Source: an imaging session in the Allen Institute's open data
# Deep visual cortex signals a changed picture, and the legs answer before the tongue

By its score, this mouse was poor at its job. It was meant to lick whenever a flashing picture changed, and it earned water on only 62 of 214 chances. Its visual cortex and its legs tell a different story. Pooled activity deep in primary visual cortex distinguished a changed picture from a repeated one about 80 ms after it appeared. By 150 ms the running mouse was slowing down. The lick came about half a second later, often just too late to count.

The mouse also passed through three states: it ran while ignoring the spout, it rested, and then it played. Taking up the game did little to the cortical change signal. Running and resting mattered much more, because they shifted which cells were active. A few cells fired between pictures, almost only while the mouse ran. Another small group supplied nearly half of all firing when it rested.

## The circuit and the experiment

Primary visual cortex (V1) receives the retinal image by way of the thalamus. Its layer 5 is a main exit, sending axons to other cortical areas and to structures that steer movement, including the superior colliculus and striatum. This session followed 151 excitatory cells, about five of them probably duplicates of a neighbour, in one plane 375 µm deep. That is nominally the top of layer 5. The animal was a 110-day-old male, head-fixed on a running disc.

The cells carried the calcium indicator GCaMP6f and were imaged 31 times a second. "Firing" below means firing inferred from calcium, which favours bursts over single spikes. The neuropil, the mesh of axons and dendrites between the cell bodies, gives a second, pooled measure of local activity.

For an hour, one of eight natural pictures flashed for 250 ms every 750 ms, repeating until another replaced it. A lick within 750 ms of the change earned water, while licking too soon postponed the change. About one flash in 25 was omitted. The mouse had learned the task on other pictures and had met these eight in four earlier sessions. Five minutes of grey screen came before and after the task, and a short, repeated film ended the session.

## Many misses were detections with a slow lick

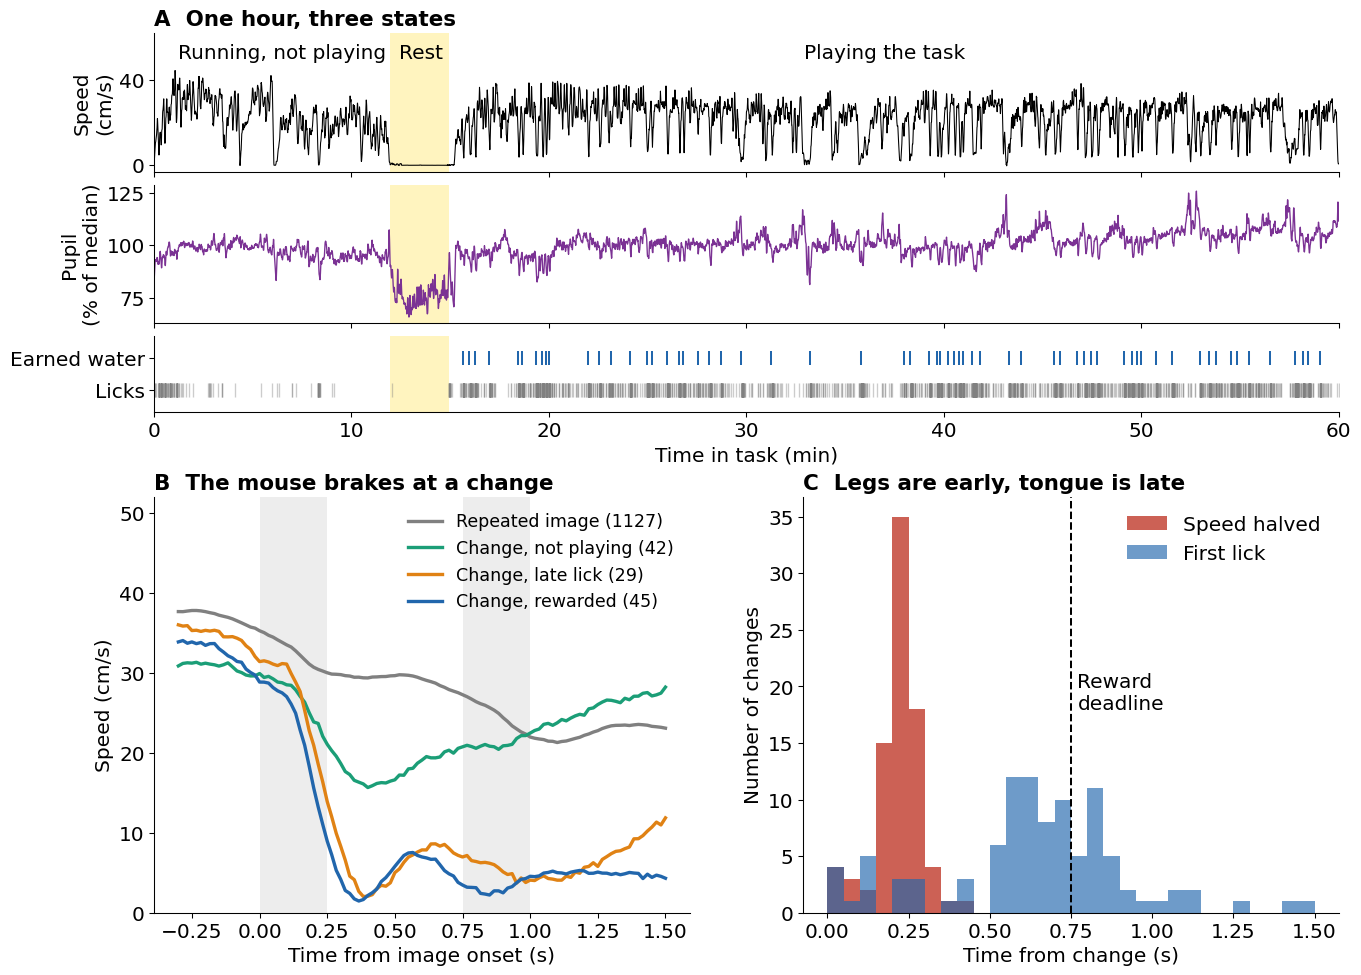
After five free drops of water, the mouse let 75 changes pass without earning any. It ran until minute 12, barely licking. It then stood still for three minutes while its pupil narrowed by 23%. From minute 15 it played, and was rewarded on 62 of 141 changes (44%).

Much of this play was guessing. The mouse stopped to lick about every five seconds, some 420 times in all, and only about a quarter of these bouts followed a change. Nineteen of its 62 rewards came from licks within 450 ms of the change, about as many as luck would give.

The disc showed real detection, and much earlier than the spout. Call it a brake when a running mouse has lost more than half its speed about half a second after a flash. While playing, the mouse braked at 75% of changes and at 22% of repeats that came after a similar pause in licking. Speed on the two kinds of flash parted at 130–150 ms, and in a typical brake it had halved by 220 ms. The lick that followed came at a median of 680 ms, close to the deadline.

Of the 79 misses in this period, 32 were followed by a lick between 750 ms and 1.5 s, where guessing predicts about 17. The excess lay just past the deadline: 24 licks came within 250 ms of it, against about five expected. The mouse braked on 60% of the misses that found it running. Even in the opening minutes, when it hardly licked, it braked at 43% of changes against 9% of repeats.

Mice in this task typically stop running in order to lick (Garrett et al., 2020, eLife). The brake is therefore probably the first step of a learned sequence, which can be launched without being finished. An innate pause at something new could also contribute. Either way, this mouse had begun to act while the picture was still on the screen.

## About ten cells name each picture

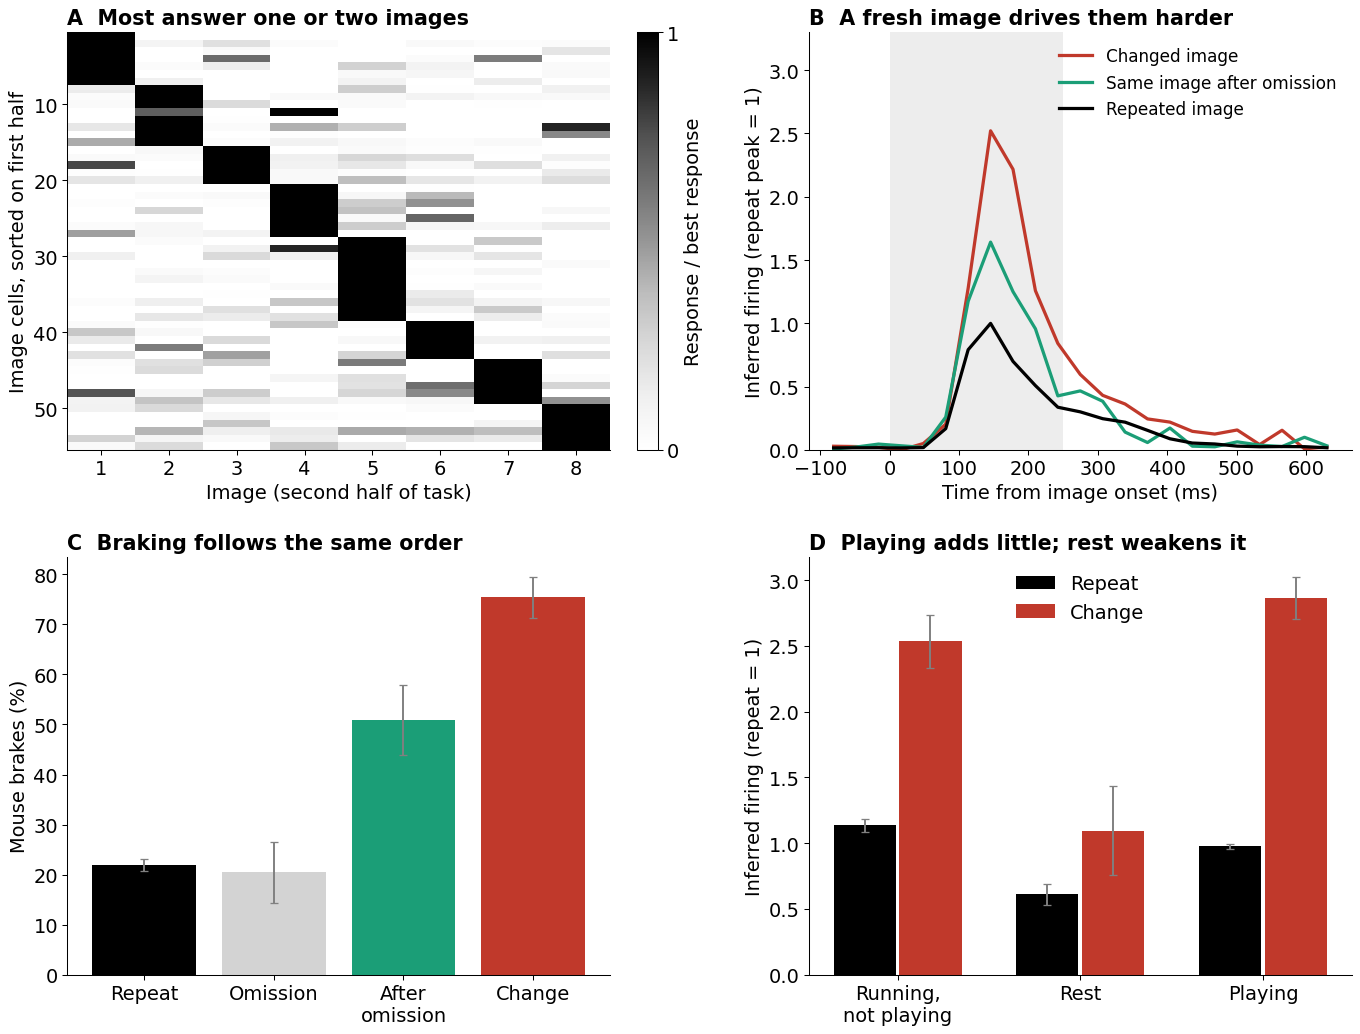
Fifty-five cells (36%) answered at least one picture with a reliable rise in fluorescence of more than 2%. None did so when flash times were scrambled. These "image cells" were highly selective: 35 answered one picture, 16 answered two and four answered three. Each picture recruited 8 to 15 of them. All but one kept the same favourite from the first half-hour to the second (panel A).

So few cells were enough. On held-out flashes, the first 160 ms of population activity identified the picture 94% of the time, where guessing gives about one in eight. Many of the remaining cells were visual too. The film reliably drove 64 cells, and 35 of these were not image cells. Eight pictures probably missed the features they need, though the mouse also stood still for most of the film, so its state differed too.

The image cells formed no map. Beyond 20 µm, where light from neighbours stops mixing much, similarity of preference was unrelated to distance (correlation 0.01). Their flash-to-flash fluctuations were nearly independent, with average correlations of about 0.04 or less, slightly higher between neighbours. Two cells shared more, about 0.07, while a picture drove them both, and it mattered little whether they had the same favourite. Each cell thus gives a largely separate reading of the picture, which helps so small a group to be reliable.

## Cells and legs both respond to freshness

Image cells fired 2.4 times as much when their favourite arrived as a change as when it was a repeat (panel B). Fifty of the 55 leaned this way. The size depends on the measure: the ratio was about 2.4 in the neuropil but 1.4 for the cells' rise in fluorescence. Almost all of the extra firing was gone by the second flash. In the neuropil and in pooled firing, the difference was already present about 80 ms after onset, some 50–70 ms before the disc slowed. In image cells viewing their favourite, it emerged from about 110 ms.

Omissions suggest what this signal means. After a skipped flash the same picture returns, so nothing has changed, but the circuit has had 1.25 s of grey instead of 0.5 s. Image cells then fired 1.6 times their usual amount, partway to a change response. The mouse was partway fooled too (panel C). It braked at 26 of 51 such returns (51%), where 22% was expected for the time since its last lick. The omission itself drew brakes only at the background rate, 20%.

The likely mechanism is adaptation. A picture weakens the pathways it uses, these recover over seconds, and a different picture finds its own pathways rested. A network with depressing synapses reproduces both the neural adaptation and the errors that mice make after omissions in this task (Hu et al., 2021, PLoS Computational Biology). This session finds the same pattern in deep V1 and in the animal's earliest measured movement. It cannot say which synapses adapt.

The signal did not need the mouse to play (panel D). Scaled to each picture's average repeat, the cells serving that picture gave a change response of 2.5 while the mouse ignored the spout and 2.9 while it played, a difference within noise. It did grow slowly, from 2.3 in the first quarter-hour of play to 3.4 in the last, while the cells' repeat response held steady. The neuropil's response to repeats was about a quarter smaller during play, but that decline began well before the mouse took up the game and looks like slow habituation.

## Local activity predicts the brake better than the reward

Over the whole response, rewarded changes evoked no more activity than missed ones, and if anything slightly less. That is unsurprising when a reward often hinged on luck or on a tenth of a second of tongue timing.

Braking was more closely tied to cortex. The neuropil response was 2.8 times its repeat level on changes that drew a brake, and 2.1 times on those that did not. Part of this gap was present between 65 and 130 ms, before the disc slowed: 2.2 on 106 changes with a brake, against 1.8 on 52 without. The early difference survived allowance for picture, speed, pupil, gaze, brain motion and time in the session (p about 0.01), and rewarded changes showed a weaker lead in the same window. Image cells leaned the same way, but their difference did not survive those allowances. The link therefore rests on the pooled signal, which includes incoming axons.

One picture, the fourth in the figure, was a blind spot. The mouse braked at only 5 of its 22 arrivals, against 74% for the other seven. Yet the cells identified it correctly on every arrival, and it drove the strongest repeat response of all eight, about half of it from one cell. It also had the smallest ratio of change to repeat response in firing, fluorescence and neuropil alike; in pooled firing the ratio was 1.7, against 2.4 to 5.5 for the rest. Across all eight pictures, however, that ratio did not significantly predict braking.

Nor did the mouse simply act on a jump in total firing. The overlooked picture raised firing 3.7-fold over the preceding flash, the largest jump of the eight. Another picture raised it not at all, yet drew brakes on 15 of 19 arrivals. One guess is that the circuits reading V1 weigh each group of cells against its own usual response.

Brakes at ordinary repeats had no early signature in either cells or neuropil. Stopping therefore does not itself create the early signal. Those false alarms probably arise elsewhere, as part of the mouse's rhythm of guesses.

## A few cells fire in the gaps, if the mouse is running

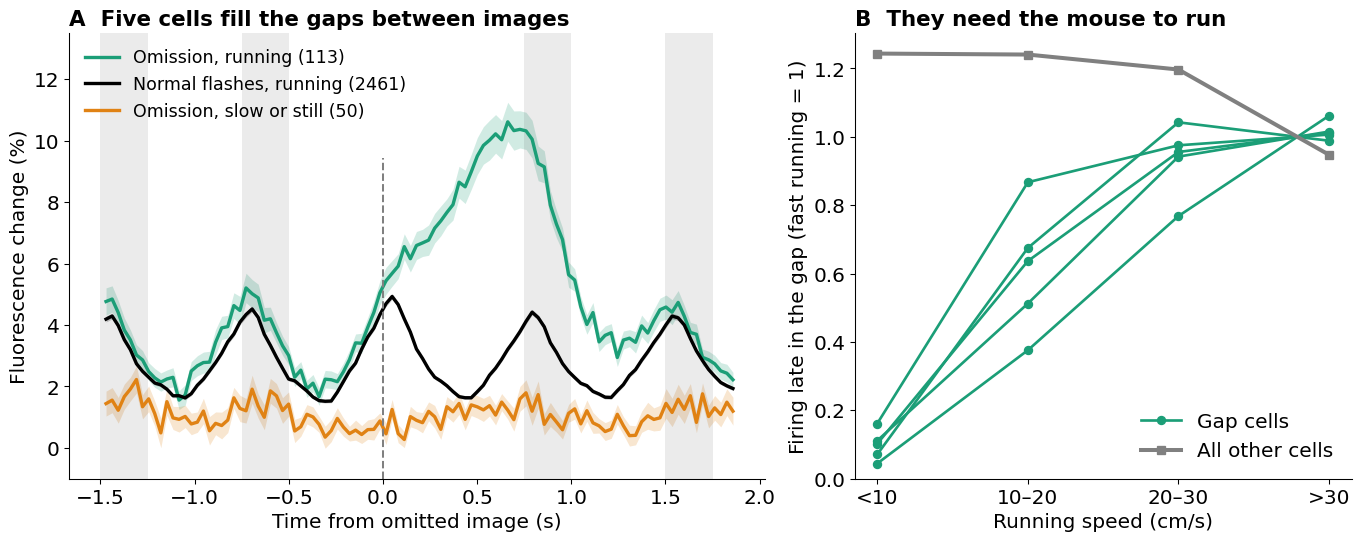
Most cells were quiet during an omission, but five (3%) grew steadily brighter until the next picture arrived. These "gap cells" supplied 44% of all firing during omissions, and two of them gave about two-thirds of that. On ordinary cycles their combined signal climbed through each grey interval and fell when the picture came on.

Three of them, and one further cell, were suppressed by every one of the eight pictures. Their firing dropped by 71–97%, was near its floor within about 100 ms, and began to recover about 250 ms after the picture vanished. The dip was visible in their raw fluorescence even as the surrounding neuropil brightened.

All five gap cells depended on running. When the playing mouse slowed below 10 cm/s, their combined firing late in the gap fell to about a tenth of its level during fast running. The other cells together rose by 24%. The pupil was only 3% smaller during these pauses, and the drop also occurred without licking, so locomotion explains it better than general arousal or drinking.

A ramp toward a missing picture looks like expectation, but much of it needs no prediction. The same cells fired during minutes of plain grey whenever the mouse ran, at 0.4 to 2.8 times their usual late-gap rate. Running probably supplies a steady drive, which each picture interrupts through broadly tuned inhibition. Omissions did evoke two to five times more firing than steady grey, so a rebound, or a true timing signal, adds something.

This profile is best known in VIP inhibitory neurons, which ramp between familiar pictures and through omissions. Such ramps are rare in upper-layer excitatory cells (Garrett et al., 2020), and suppression by high-contrast patterns is rare in excitatory cells generally (Millman et al., 2020, eLife). The few found here may share an input with VIP cells or be released from inhibition by them. That is a guess. Their identity rests on the genetic label alone, and the strongest has an elongated outline that could be the dendrite of a deeper cell.

## Rest shifts the firing to different cells

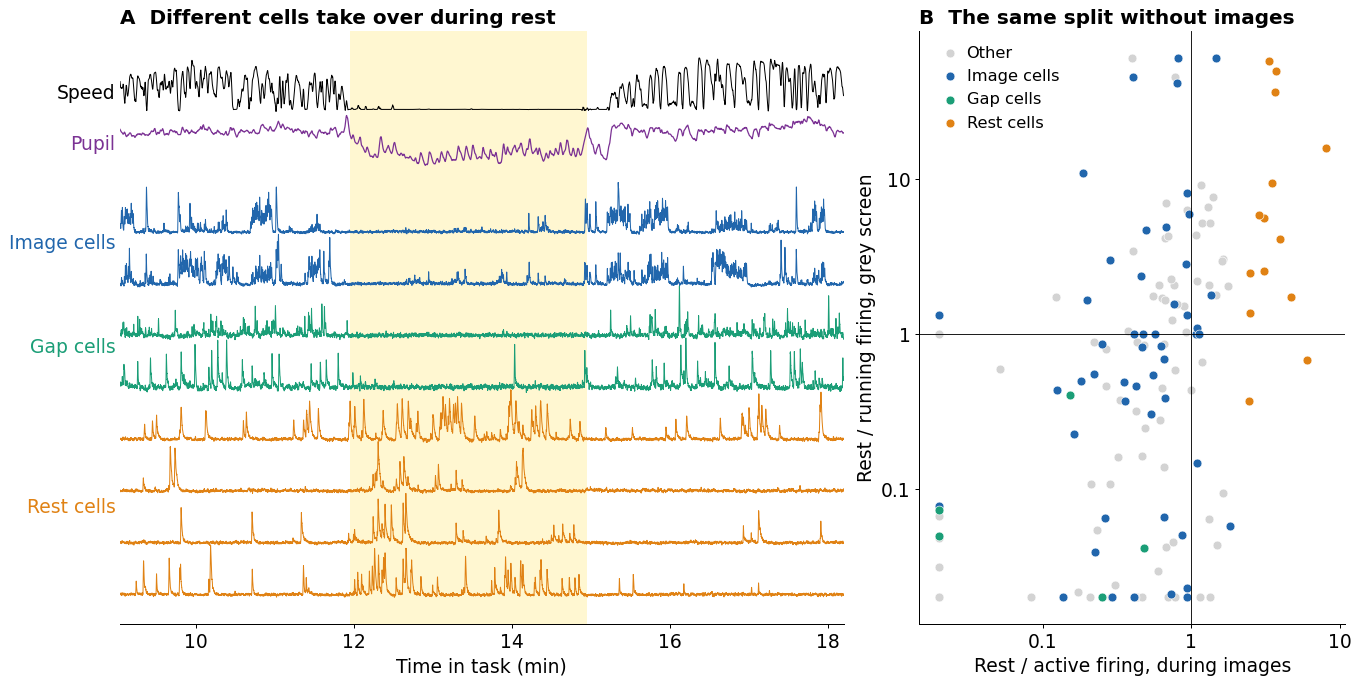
During the three-minute rest, total firing was 93% of its usual level. That steady total hid a large exchange, shown in panel A for some of the clearest cells. Firing fell by more than half in 62 of 146 distinct cells, against 34 in a typical active stretch of equal length. Image cells gave 61% of their usual repeat response. Their response to the 15 changes in this period fell to 1.1 on the scale used above, from 2.5–2.9. The population identified the picture on 74% of flashes, down from 94%.

Fourteen other cells more than doubled their firing, and none was an image cell. Sparse cells fluctuate enough for that count to arise by chance, but these "rest cells" repeated the behaviour. In a separate 77 seconds of quiet standing before a grey screen, 12 of the 14 again fired more than during running, by a median of about fivefold. Their share of all firing on grey rose from 10% during running to nearly half when the mouse stood with a small pupil, and to 28% over all its standing. Across cells, the effects of the two rests correlated at 0.45, while active stretches reached at most 0.19.

The eye drifted during the rest, but active periods with similar horizontal gaze kept 94% of the image response; a small vertical shift could not be matched. Brief pauses during play kept 91%. Resting brightness stayed within about 3% in most cells, which argues against a loss of focus. Image cells thus seem to follow arousal, whereas gap cells follow the legs. In keeping with this, the resting pupil swelled and shrank every five to seven seconds, and image cells fired most about a second before each peak (correlation 0.33, from this one episode).

The neuropil's response to repeats did not shrink during rest, although its response to changes fell by about a third. Visual input was probably still arriving, while the image cells turned less of it into firing. Lower levels of acetylcholine and noradrenaline, which are known to accompany a small pupil, are a possible cause. What makes the rest cells prefer that state is unknown.

## Eye movements boost the response to an old picture

The mouse made about 14 rapid eye movements a minute while ignoring the task and about 7 while playing. When one shifted the gaze during a grey gap, the next repeat drove image cells twice as hard as a repeat seen with a steady eye (1.9 against 0.9, over 204 such flashes). The boost remained after allowing for speed and pupil, and was about as large as that after an omission. Slowing down without an eye movement gave no such boost.

Adaptation predicts this, since a shifted picture falls on rested inputs. But firing also rose about 1.5-fold after eye movements on a grey screen. V1 is known to receive a non-visual eye-movement signal from the pulvinar (Miura and Scanziani, 2022, Nature). Here eye movements tended to coincide with stops, and stops alone gave a similar rise on grey, so the sources cannot be separated.

These self-made surges pose a problem for any circuit that treats extra activity as a change. The mouse braked at only 4 of the 16 that could be tested, close to its background rate. The sample is small, but like the overlooked picture it hints that the brake listens to more than the total.

## What this adds up to

In this one mouse, a small and stable set of deep V1 cells reported which picture was present and how fresh it was, whether or not the animal used the report to get water. The signal came just ahead of the brake, and its partial recovery after an omission matched a mistake the mouse made. Whether these cells cause the brake, perhaps through the colliculus or striatum, is untested. What the layer sends onward also depends on the animal's state: mostly pictures and the gaps between them while it runs, and a growing share of sporadic bursts from other cells when it rests.

